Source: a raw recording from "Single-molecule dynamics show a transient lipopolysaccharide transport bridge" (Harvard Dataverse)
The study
The authors film single dye-labelled subunits of the machine (LptA, B, C, D or E), which carries LPS from the inner to the outer membrane, in bacteria inferred to be live Escherichia coli. Some recordings vary LptC, an LptC-LptA fusion or LPS synthesis (LpxC inhibition), each with controls.

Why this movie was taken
It is one of many tracking recordings, an uninduced control (no arabinose) for cells carrying arabinose-inducible LptC(G153R), a mutant with disrupted binding to LptA. Grey spots are labelled LptC, the inner-membrane-anchored subunit (tag and dye unknown). TIRF lights only the cell side next to the coverslip. Single panel, no cell outlines, no stimulus. 150 frames, 0.10 s apart, 0 to 15.2 s, the start of a 41 s recording; a spot-rich 30.7 µm square, 0.080 µm per pixel. Smoothed, static background subtracted, fixed contrast (brightest objects saturate), no bleach or drift correction. Spots are diffraction-limited and can vanish by bleaching, blinking or leaving the lit zone; some may be dye stuck to the glass. Brightness and spot counts cannot be compared between movies.

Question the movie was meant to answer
How do single LptC molecules behave over time when the mutant LptC is not induced, as a baseline for induced cells?

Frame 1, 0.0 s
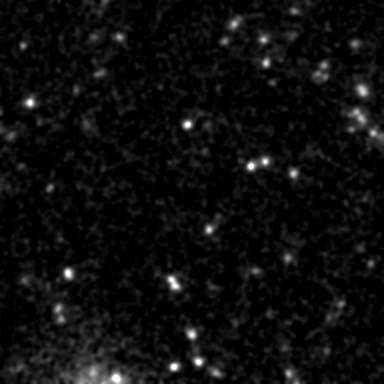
In *E. coli*, LPS is made at the inner membrane and must cross the aqueous periplasm to build the outer leaflet of the outer membrane. Earlier work shows how: the ATPase LptB2FG extracts LPS, LptC passes it to a bridge of LptA, and LptD/E inserts it outside. LptC has one transmembrane helix, which sits between LptF and LptG [PMC6744409], and a periplasmic domain that docks onto LptA. A complete bridge ties LptC to the outer membrane and should hold it nearly still, whereas unbridged LptC should diffuse in the inner membrane. Mobility can therefore report bridge state, and this recording gives the baseline without induced LptC(G153R), which docks poorly onto LptA.

At this moment a few dozen labelled LptC spots are visible, sparse enough to follow mostly one by one. Several lie close together, including a touching pair about 0.5 µm apart, near enough to share one cell, though no outlines confirm that. Brighter spots may hold more than one dye or lie nearer the glass; dimmer, blurred ones may be moving or deeper. The haze around one spot group is probably out-of-focus or unresolved fluorescence. One frame cannot separate bridged from free LptC, or from dye stuck to glass; persistence and displacement will be the test.

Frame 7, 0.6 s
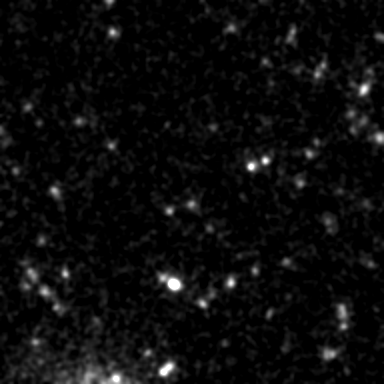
LptC already splits into two behaviours. A few molecules hold position in every frame for 0.6 s: the bright pair about 1.2 µm apart and the spot at the edge of the haze stay put within about a spot width. Elsewhere spots shift, blur, appear or vanish within one to three frames, so most of the early pattern has been replaced. This fits LptC diffusing in the inner membrane beside a smaller confined set, though dye on the glass would also stay still.

Disappearance need not mean release: one bright spot stayed in place through 0.2 s and was gone at 0.3 s, as with bleaching, blinking or a fast departure. The touching pair dimmed by 0.2 s; from 0.3 s one spot there brightened to saturation, with a dimmer neighbour beside it. Dye recovery, a new arrival or movement nearer the glass could explain this; it does not demonstrate LptC assembly. Longer tracks are needed to assign bridge states.

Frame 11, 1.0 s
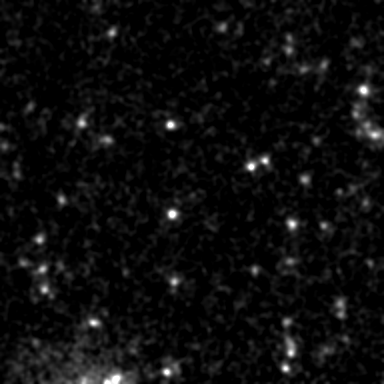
Labelled LptC keeps its two behaviours through 1.0 s. The bright pair 1.2 µm apart holds position, and a dimmer spot to its south stays within about 0.1 µm for all five frames, so confinement is not limited to the brightest spots. This suits LptC anchored through a bridge, although stuck dye still fits.

The saturated spot collapses in one step between 0.7 and 0.8 s, leaving a dim signal that wanders by roughly half a micrometre. Gradual dispersal looks unlikely; bleaching, blinking or rapid departure fits better, and the remaining signal could be its former neighbour or another dye. Its brightening therefore lasted only about 0.5 s and gives no evidence of stable LptC assembly.

Elsewhere, one molecule brightens abruptly at 1.0 s where there was only a faint signal. Other LptC forms a streaked, aligned row nearly 4 µm long, probably molecules moving within one cell or adjoining cells, but without outlines this is a guess.

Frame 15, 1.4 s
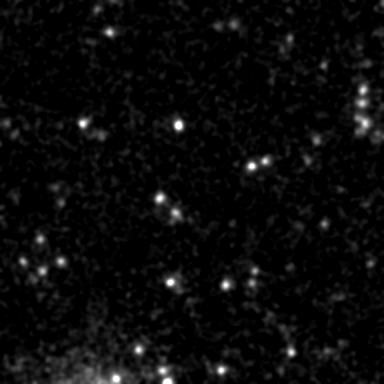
Most of the visible changes are in the mobile LptC, while the confined set stays anchored. The bright pair has now held position for 1.4 s, and so has the dim molecule to its south. The aligned row has dissolved except for one molecule, which is fixed within about 0.1 µm in every frame. That row therefore mixed mobile and confined LptC, as expected if free and bridged molecules coexist, though the fixed one could be stuck dye.

Southwest of the pair, a second spot appears at 1.3 s about 1.6 µm from a bright, nearly stationary one. Both are visible together, and a 0.1 s jump that long is too fast for typical membrane-protein diffusion, so dye recovery or entry into the lit zone is likelier than separation. Farther south, one spot brightens, shows two barely resolved lobes about 0.3 µm apart at 1.2 s, then becomes one main spot: probably a passing overlap, not proof of binding. Another molecule, steady through 1.2 s, dims and is lost by 1.4 s, so bleaching or blinking may cut confined tracks short.

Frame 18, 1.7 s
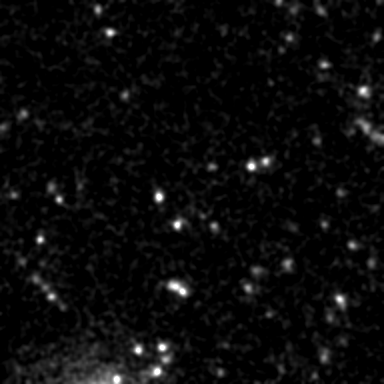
The bright LptC held southwest of the pair since 0.9 s now moves, while the signal that appeared beside it at 1.3 s stays within about 0.2 µm. The older molecule travels about 1 µm away in 0.3 s, with steps of roughly 0.4 and 0.5 µm, then about 0.1 µm. Its new neighbour hardly shifts, so whole-cell or stage drift cannot explain the motion. A hold followed by unequal steps suits LptC leaving a confined state to diffuse in the inner membrane, as release from a bridge would allow; dye stuck to glass would not do this. The hold was short, and the final short step is too brief to call bridge capture.

The bright pair 1.2 µm apart still holds position, as anchored LptC or stuck dye would. Three bright, well-separated molecules dim in place at 1.5 s and are gone at 1.6 s. Bleaching or blinking fits better than diffusion, so their loss says nothing about bridge lifetime.

Farther south, a second spot brightens about 0.7 µm from a bright one by 1.7 s, after fainter signal there earlier. In the southwest, LptC forms a new line about 3 µm long, probably several molecules sharing one cell.

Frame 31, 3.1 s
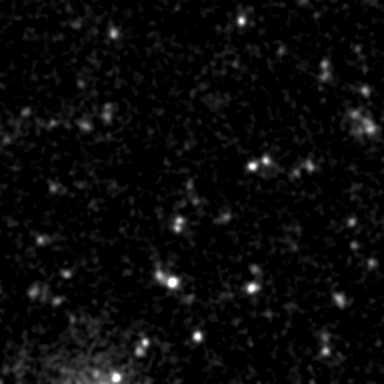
LptC signals now vanish and return at the same place, so a dark interval is not proof that a molecule has left. Southwest of the bright pair, the molecule that had moved by 1.7 s is missing at 1.9 s and back by 2.1 s within about 0.1 µm of its old position. Blinking is the simplest reading, although another LptC could have arrived there. After a dimmer shift of about 0.5 µm by 2.3 s, signal stays within about 0.2 µm to 3.1 s, as a mobile LptC caught by a bridge might; the drop in brightness leaves replacement open. A second signal lies about 0.6 µm from it at the end. The neighbour that lit at 1.3 s, still for 0.6 s, vanishes in place at 2.0 s.

Other LptC stays put for the whole 1.4 s: the bright pair, the spot at the haze edge, and a dim molecule farther south that keeps within about 0.2 µm. The dim molecule's neighbour shifts roughly 0.6 µm by 1.9 s, holds at 2.1 s, is lost, and a bright signal reappears nearby by 3.1 s. Drift therefore does not explain the contrast, but stuck dye still could.

The close doublet nearly goes dark at 2.7 s, then signals reappear along a roughly 3 µm axis, probably several LptC moving and blinking within one cell.

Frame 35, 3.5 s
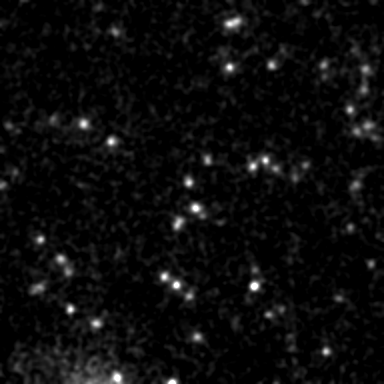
LptC keeps its mobile and confined behaviours, and one site argues against lasting assembly. The two-signal site southwest of the bright pair brightens from 3.2 s, saturates at 3.3 s, and by 3.4 s is back to a dimmer two-lobed shape in nearly the same place. A passing LptC or brief dye recovery would explain this; a complex gaining subunits should stay bright unless its dyes bleached.

In the northwest, one LptC signal disappears after 3.3 s while another, about 2.7 µm away, persists through 3.5 s. Both are visible at 3.3 s, so this is replacement, not one long hop. The later signal moves only about 0.3 µm, although 0.2 s is too short to call it bridged.

South of the centre, LptC lines up in a row about 2.5 µm long. Its southeastern member hardly moves throughout, while the middle signal shifts only a few tenths of a micrometre and fluctuates in brightness. The bright pair stays fixed, as anchored LptC or stuck dye would.

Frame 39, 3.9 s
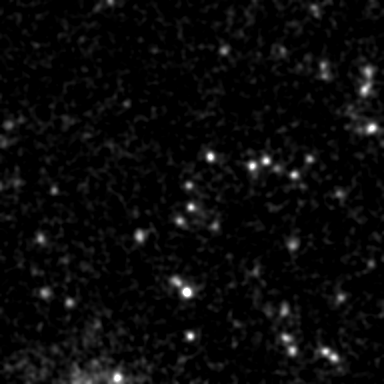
LptC keeps exchanging between visible and dark states while some molecules stay held. In the row south of the centre, the northwestern signal brightens at 3.6 s, dims in place at 3.7 s and is lost at 3.8 s. The southeastern one, about 2.2 µm away and shifting only about 0.3 µm, saturates from 3.8 s. Because both are visible at 3.7 s, no single LptC ran along the row; dye fluctuation or a second molecule arriving is likelier.

In the southwest, two LptC signals close from roughly 1.3 to 0.8 µm, then separate again by 3.8 s. A neighbour stays within 0.1 µm, so this looks like independent local diffusion, not drift or stable pairing. Both are gone at 3.9 s.

A bright, stationary molecule southeast of the centre persists through 3.7 s and vanishes by 3.8 s, more consistent with bleaching or blinking than gradual release. The bright pair remains fixed, still compatible with bridged LptC or stuck dye.

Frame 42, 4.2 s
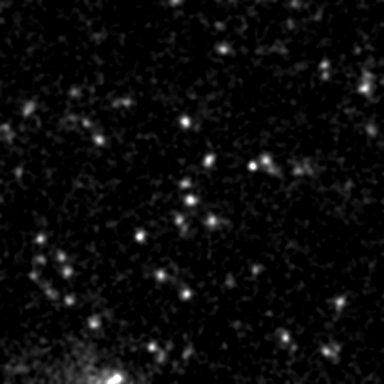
LptC mobility differs between close neighbours, which is hard to explain by drift. Southwest of the bright pair, one molecule holds for a frame and then moves about 0.6 µm by 4.2 s, while another, initially about 1.4 µm away, stays within roughly 0.1 µm. A second lobe appears about 1 µm from the stationary one at 4.1 s and fades, probably a passing LptC. To the northwest, another signal takes steps of about 0.5 and 0.4 µm, as expected for inner-membrane diffusion.

In the row south of the centre, the southeastern LptC dims slightly but stays in place. The signal near it gives way to one about 1.2 µm farther along the row; both are faintly visible at 4.1 s, so this is exchange of visible dyes, not one hop. The isolated molecule below dims at 4.1 s and leaves its site by 4.2 s, through bleaching, blinking or movement. The bright pair remains fixed, so bridging and stuck dye are still unresolved there.

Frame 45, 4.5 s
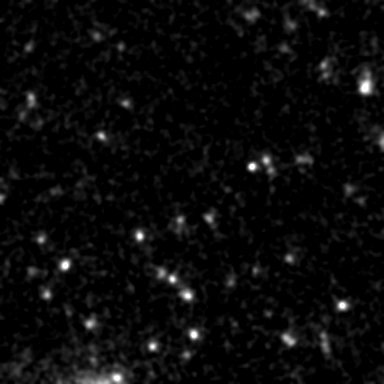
LptC in the row south of the centre is probably flickering in place. The southeastern molecule is lost at 4.3 s, faint at 4.4 s, and bright again at 4.5 s within about 0.2 µm of its old site, as expected for a blinking, held molecule. Another LptC becomes bright about 1.8 µm away by 4.4 s; all three members are visible at 4.5 s, so they are separate molecules, perhaps in one cell.

In the west, two LptC signals close from about 1.3 to 0.9 µm, become one elongated signal at 4.4 s, then a compact, saturated spot at 4.5 s. A mobile LptC probably passed within the resolution limit of another, although bleaching of one could mimic this. Structures show one LptC per LptB2FGC complex, so overlap need not mean joint assembly.

North of the centre, two bright LptC fade abruptly by 4.3 s, one of them after only a single bright frame, suggesting bleaching, blinking or a brief visit to the lit zone. The bright pair stays fixed, its bridge state still unresolved.

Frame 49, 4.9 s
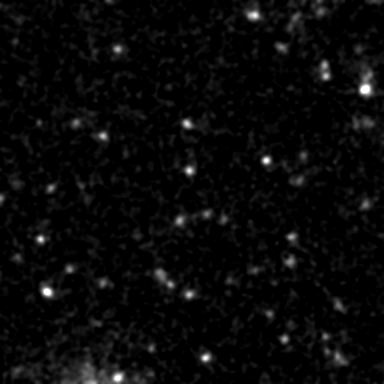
One member of the long-lived LptC pair goes dark for the first time in the frames shown. Its western molecule is still in place at 4.8 s and missing at 4.9 s, while its partner, 1.2 µm away, has not moved. A loss this abrupt fits bleaching or blinking better than release from a bridge, because freed LptC diffusing in the inner membrane would probably leave a displaced or blurred signal nearby. Bleaching would also extinguish dye on the glass, so its earlier stillness remains ambiguous.

Other steady molecules south and southwest of the centre disappear or fade sharply in separate frames, at 4.7, 4.8 and 4.9 s. This staggered loss suggests independent dye events, not a common change in the cells.

In the row south of the centre, the southeastern LptC stays within about 0.2 µm while brightness alternates between two neighbouring sites 1 µm apart. Both are visible again at 4.9 s, which favours two flickering or locally moving molecules. In the west, one held LptC fades and then recovers to saturation within about 0.3 µm.

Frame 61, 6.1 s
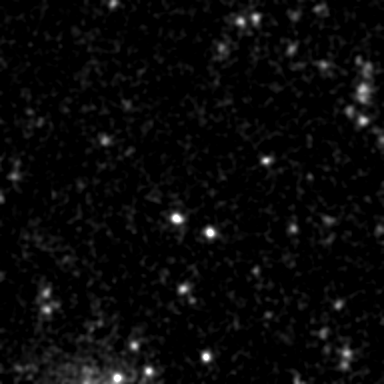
The surviving member of the long-lived LptC pair stays fixed, while its western partner never reappears in the frames shown. A dark interval of about 1.2 s favours bleaching over the brief blinks seen earlier, though a long blink remains possible.

In the row south of the centre, the southeastern signal is absent at 5.1 and 5.3 s, faint at 5.5 s and saturated at 5.9 s. By 6.1 s the main signal lies about 0.9 µm northwest, with a faint one near the old site. This weakens my reading of one blinking, held molecule: LptC may have moved, or several may share the region.

In the southwest, LptC gains a visible neighbour by 5.3 s. Both persist to 6.1 s, roughly 1.3 to 1.6 µm apart, suggesting independently confined molecules rather than one complex.

The isolated saturated spot seen only at 5.7 s, north of the centre, could be stray dye or a detector hit; it gives no evidence of LptC clustering.

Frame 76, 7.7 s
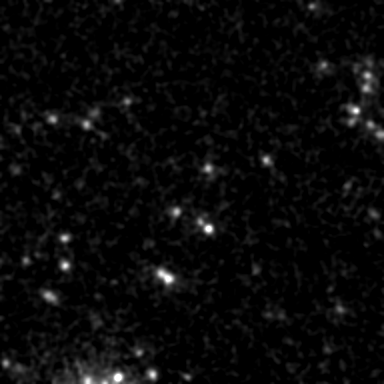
LptC held at one site can later shift, so a stationary track need not stay confined. Southwest of the long-lived pair, the northwestern of two bright signals 2.9 µm apart stays within about 0.1 µm until 7.3 s, then lies roughly 0.5 µm away and dimmer at 7.7 s. The pair's surviving member and the haze-edge molecule do not shift, which excludes field-wide drift. Release from a bridge would explain this, but so would replacement by another LptC.

Its southeastern neighbour disappears at 6.3 s, returns by 6.6 s and then varies in position by up to about 0.6 µm, suggesting blinking plus local diffusion.

In the west, LptC signal alternates between two sites: the southern one is visible at 6.9 s, the northern at 7.1 and 7.3 s. Both appear at 7.7 s, favouring two flickering molecules, the northern one shifting about 0.6 µm.

South of these pairs, two LptC 0.7 µm apart brighten by 7.7 s near where two earlier signals faded. Their origin cannot be traced, and proximity alone does not show assembly.

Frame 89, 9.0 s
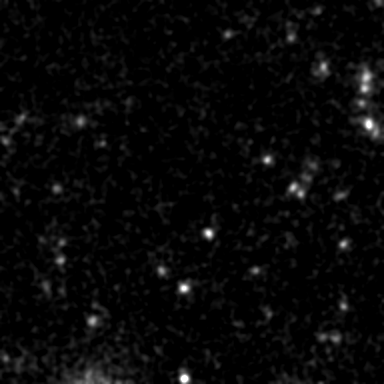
LptC near the earlier doublet, south of the centre, seems to spread, but several molecules share the site. Two signals lie about 0.6 µm apart at 7.7 s, 1.1 µm at 8.1 s and 2.3 µm at 9.0 s, with the northwestern one staying within about 0.4 µm. Only one shows at 8.6 s and three at 8.8 s, so LptC diffusion plus blinking explains this better than one complex splitting.

Just north, the signal that shifted at 7.7 s brightens by 8.4 s and is gone at 8.8 s, as in bleaching or blinking. Its southeastern neighbour moves about 0.5 µm by 7.9 s, then stays within roughly 0.3 µm, dimming at 8.4 s and recovering. That would suit LptC settling into a bridge, but a replacement molecule could look the same.

The haze-edge signal, steady until 7.9 s, falls abruptly at 8.0 s, is nearly dark at 8.1 s and then flickers, so a long-held signal can lose its dye within a frame or two. Southeast of the pair's survivor, LptC newly lights a group about 2.4 µm long, probably within one cell. The survivor has now stayed fixed for 9 s, far beyond what free membrane diffusion should allow; bridged LptC and stuck dye both remain possible.

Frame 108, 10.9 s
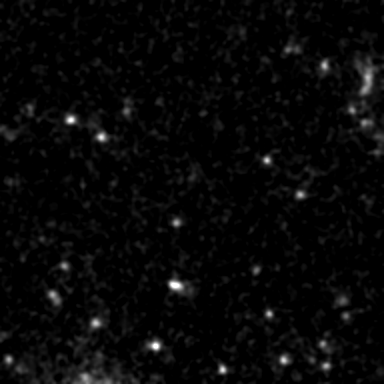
The LptC that I suggested might have settled into a bridge keeps its place through 10.2 s, about 2 s in all, then loses its confined signal. At 10.3 s only a dim row of signal just over 1 µm long lies beside the old site, and by 10.4 s that is gone. The row is not simply LptC spreading out from the site: its far end was already lit at 10.1 and 10.2 s, while the held signal was still bright in place. A second LptC that appeared nearby, with the held dye bleaching or blinking, therefore explains the event better than release from a bridge, though a short escape of the held molecule along the row at 10.3 s cannot be excluded.

To its southwest, the former doublet goes dark at 9.3 s, shows two signals about 1.3 µm apart at 10.0 s, nearly fades, and ends as a saturated, elongated spot with a dim neighbour. Blinking LptC sharing a small region explains this better than stable assembly.

In the group southeast of the pair's survivor, only one clear LptC signal remains, within about 0.1 µm of its 9.0 s place. The survivor itself is still fixed, its bridge state unresolved.

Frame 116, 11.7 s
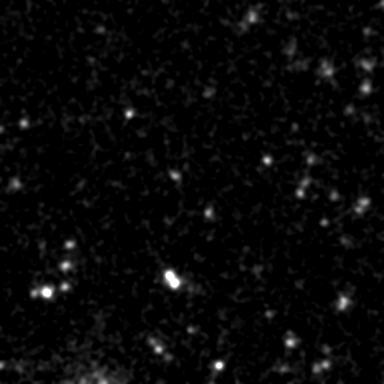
LptC south of the centre now resolves into two molecules or small groups. Two signals 0.7 to 1.0 µm apart are visible from 11.2 s and close to about 0.5 µm, dimmer, at 11.4 s. At 11.5 s a new signal lights about 1.1 µm northwest of the western one, which keeps its place within about 0.2 µm, and the eastern one is no longer separate. The western member and the newcomer then saturate together at 11.6 s, about 0.7 µm apart, too far for one LptB2FGC complex. The pair's axis turns because a partner is exchanged, not because one object rotates. Joint brightening could mean local movement toward the glass or further arrivals.

In the west, one LptC site holds within about 0.3 µm but is dark at 11.2 s. Another, roughly 1.5 µm north, lights faintly at 11.2 s, is lost at 11.6 s and returns by 11.7 s. Both show at 11.3 s, favouring two confined, blinking molecules over hopping. Farther north, two signals 2.9 µm apart flicker and are gone by 11.6 to 11.7 s without clear displacement, probably dye loss.

The long-lived pair's survivor stays fixed; near it, one held LptC regains visible neighbours.

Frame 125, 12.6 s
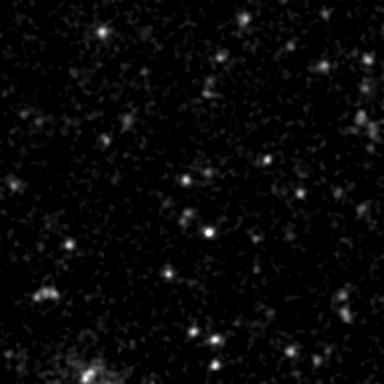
The two LptC signals south of the centre have separate fates, supporting distinct molecules or small groups over one complex. The southeastern one dims and broadens at 11.8 s and is gone by 12.0 s, through rapid motion, bleaching or blinking. The northwestern one stays within about 0.2 µm to 12.6 s, though dimmer, as confined LptC or stuck dye would.

Near the centre, LptC signal passes between sites about 1.6 µm apart. Both are faint at 12.0 s, and the southern one is bright at 12.6 s, so two fluctuating molecules explain this better than one hop. In the northwest, another LptC lights at 12.0 s about 2.9 µm from a fading signal. It then shifts only about 0.4 µm over 0.6 s, suggesting confinement, too briefly to assign a bridge.

Farther south, a dim signal disappears and returns brighter at 12.2 s at the same site, probably a held molecule blinking. The long-lived pair's survivor remains fixed, its bridge state unresolved.

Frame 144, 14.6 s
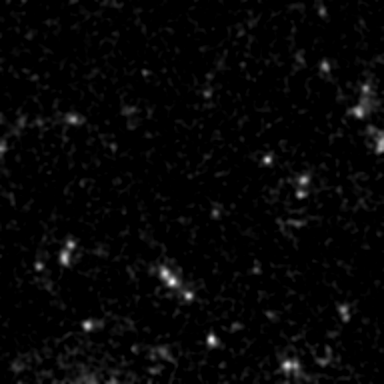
LptC southwest of the centre exchanges partners around a held site. One signal stays mostly within about 0.1 µm until 13.5 s, apart from a dim excursion of about 0.4 µm near 13.1 s. A bright signal lights roughly 0.6 µm away at 13.6 s while the old one is still visible, dimmer, in its place, and by 13.7 s the new one dominates. Because both are seen together, another LptC lighting up fits better than one molecule moving. A dim signal is back at the old site at 14.0 s. A faint neighbour lit by 13.7 s then keeps its place within about 0.1 µm as it brightens. By 14.6 s three LptC signals form a 2.6 µm row, probably in one cell; their spacings of about 0.9 and 1.7 µm exclude a single complex.

Near the centre, about half of the LptC signals seen at 13.0 s are gone by 13.3 s. One that remains travels about 0.9 µm in that time, with steps of roughly 0.5, 0.3 and 0.1 µm; signal around it then wanders, brightens at 14.0 s and fades, as diffusing LptC with dye fluctuation would.

In the west, one LptC stays within about 0.1 µm while another is seen south of it from 14.3 s. The pair's survivor remains fixed, so drift cannot explain these differences, but its bridge state is still unresolved.

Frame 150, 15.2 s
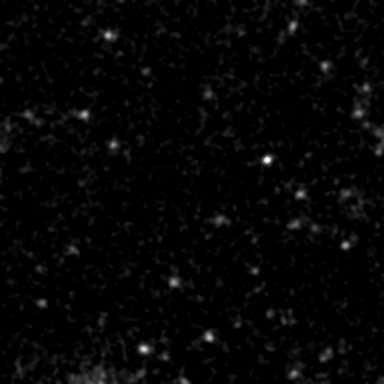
The row of LptC southwest of the centre contracts around a molecule that stays within about 0.2 µm. By 14.8 s both outer signals lie roughly 0.5 µm closer, shortening the row from 2.6 to 1.7 µm. The northwestern signal is no longer separate at 14.9 s, and the southeastern one dims and is lost by 15.1 s. Mobile LptC drifting past a bridged one would do this, then bleach or blink, but replacement also fits.

In the west, the LptC held within about 0.1 µm since 11.7 s vanishes in one step at 14.8 s, leaving no signal at its site, as single-dye bleaching would. East of the centre, one site flares to saturation at 14.8 s and falls back in place by 14.9 s, too brief for lasting assembly. South of the row, LptC goes dark at 15.0 and 15.1 s and returns within about 0.4 µm, probably blinking.

Several held molecules remain fixed throughout. The baseline over 15 s is therefore mixed mobile and confined LptC, with no evident common shift but with fewer signals visible than at the start. How many confined signals are bridged LptC rather than stuck dye remains unresolved; comparison with induced cells must test whether the mutant changes that balance.

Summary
LPS leaves the inner membrane through LptB2FG and passes to LptC, then along an LptA bridge to LptD/E in the outer membrane. A complete bridge should hold LptC nearly still, while unbridged LptC should diffuse in the inner membrane. Labelled LptC showed both behaviours from the first second. Some molecules shifted, blurred or took steps of about 0.4 to 0.5 µm (1.5–1.6 s, 4.1–4.2 s, 13.1 s). Others held within about 0.1 to 0.2 µm. One member of a bright pair stayed fixed for all 15.2 s; its partner vanished in one step at 4.9 s and was not seen again. Many signals disappeared abruptly in place, and some returned (2.1 s, 4.5 s), so dye bleaching and blinking shaped many tracks; visible signals fell from about 60 to 35 per frame. One signal held from 0.9 s moved off at 1.5 s and another shifted at 7.7 s, where release or replacement could explain the change. At 10.3 and 13.7 s a second signal was already lit beside the held one, so replacement is likelier. Brief brightenings fell back within about half a second and gave no evidence of lasting LptC assembly.

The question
The movie answers partly. Without induced mutant, LptC is a mixture of mobile and long-confined molecules, with no evident common change over 15 s except gradual loss of signal, as bleaching would give. The frames at 0.0, 3.1, 4.5, 10.9 and 15.2 s show this best: the pair's survivor and a dim signal to its south keep their places while most other signals change. Both fade gradually rather than in one step, so each may hold several dyes or be glass-bound material. Neighbours moving differently at 1.7 and 4.2 s argue against drift. The movie does not give the bridged fraction or bridge lifetime, because stuck dye also stays still and dye loss ends tracks. The concern is real: in a same-day recording with a cell image, some spots lying off the cells also stayed fixed for many seconds. Nor can this movie show what the mutant does; that needs tracks from induced cells.

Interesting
1. LptC signal recurs within roughly 0.5 µm of one site south of the centre (0.0, 3.1, 4.5, 10.9, 15.2 s), despite dark intervals and changing neighbours. A small region may repeatedly capture LptC, or a few held dyes may blink. Confidence in recurrence is high, in capture low. Imaging with cell outlines and labelled LptD, plus dye-only controls, would test this.

2. One bright LptC held for about 0.5 s, then moved about 1 µm between 1.4 and 1.7 s and slowed; after a blink and a dimmer half-micrometre shift, signal stayed near the new place for over 2 s. This could be release from one bridge and capture by another, but chance pauses or a second molecule fit too. Confidence in the movement is high, in release or capture low. Many such events, compared between intact and docking-deficient LptC with photostable dyes, would test it.

3. One held signal later shifts about 0.5 µm (7.7 s). LptC may switch between confined states, or another molecule may replace it, as the overlap of two signals suggests for a similar change at 13.6 s. Confidence is low. Sparser labelling and two-colour LptC–LptA tracking could separate these.

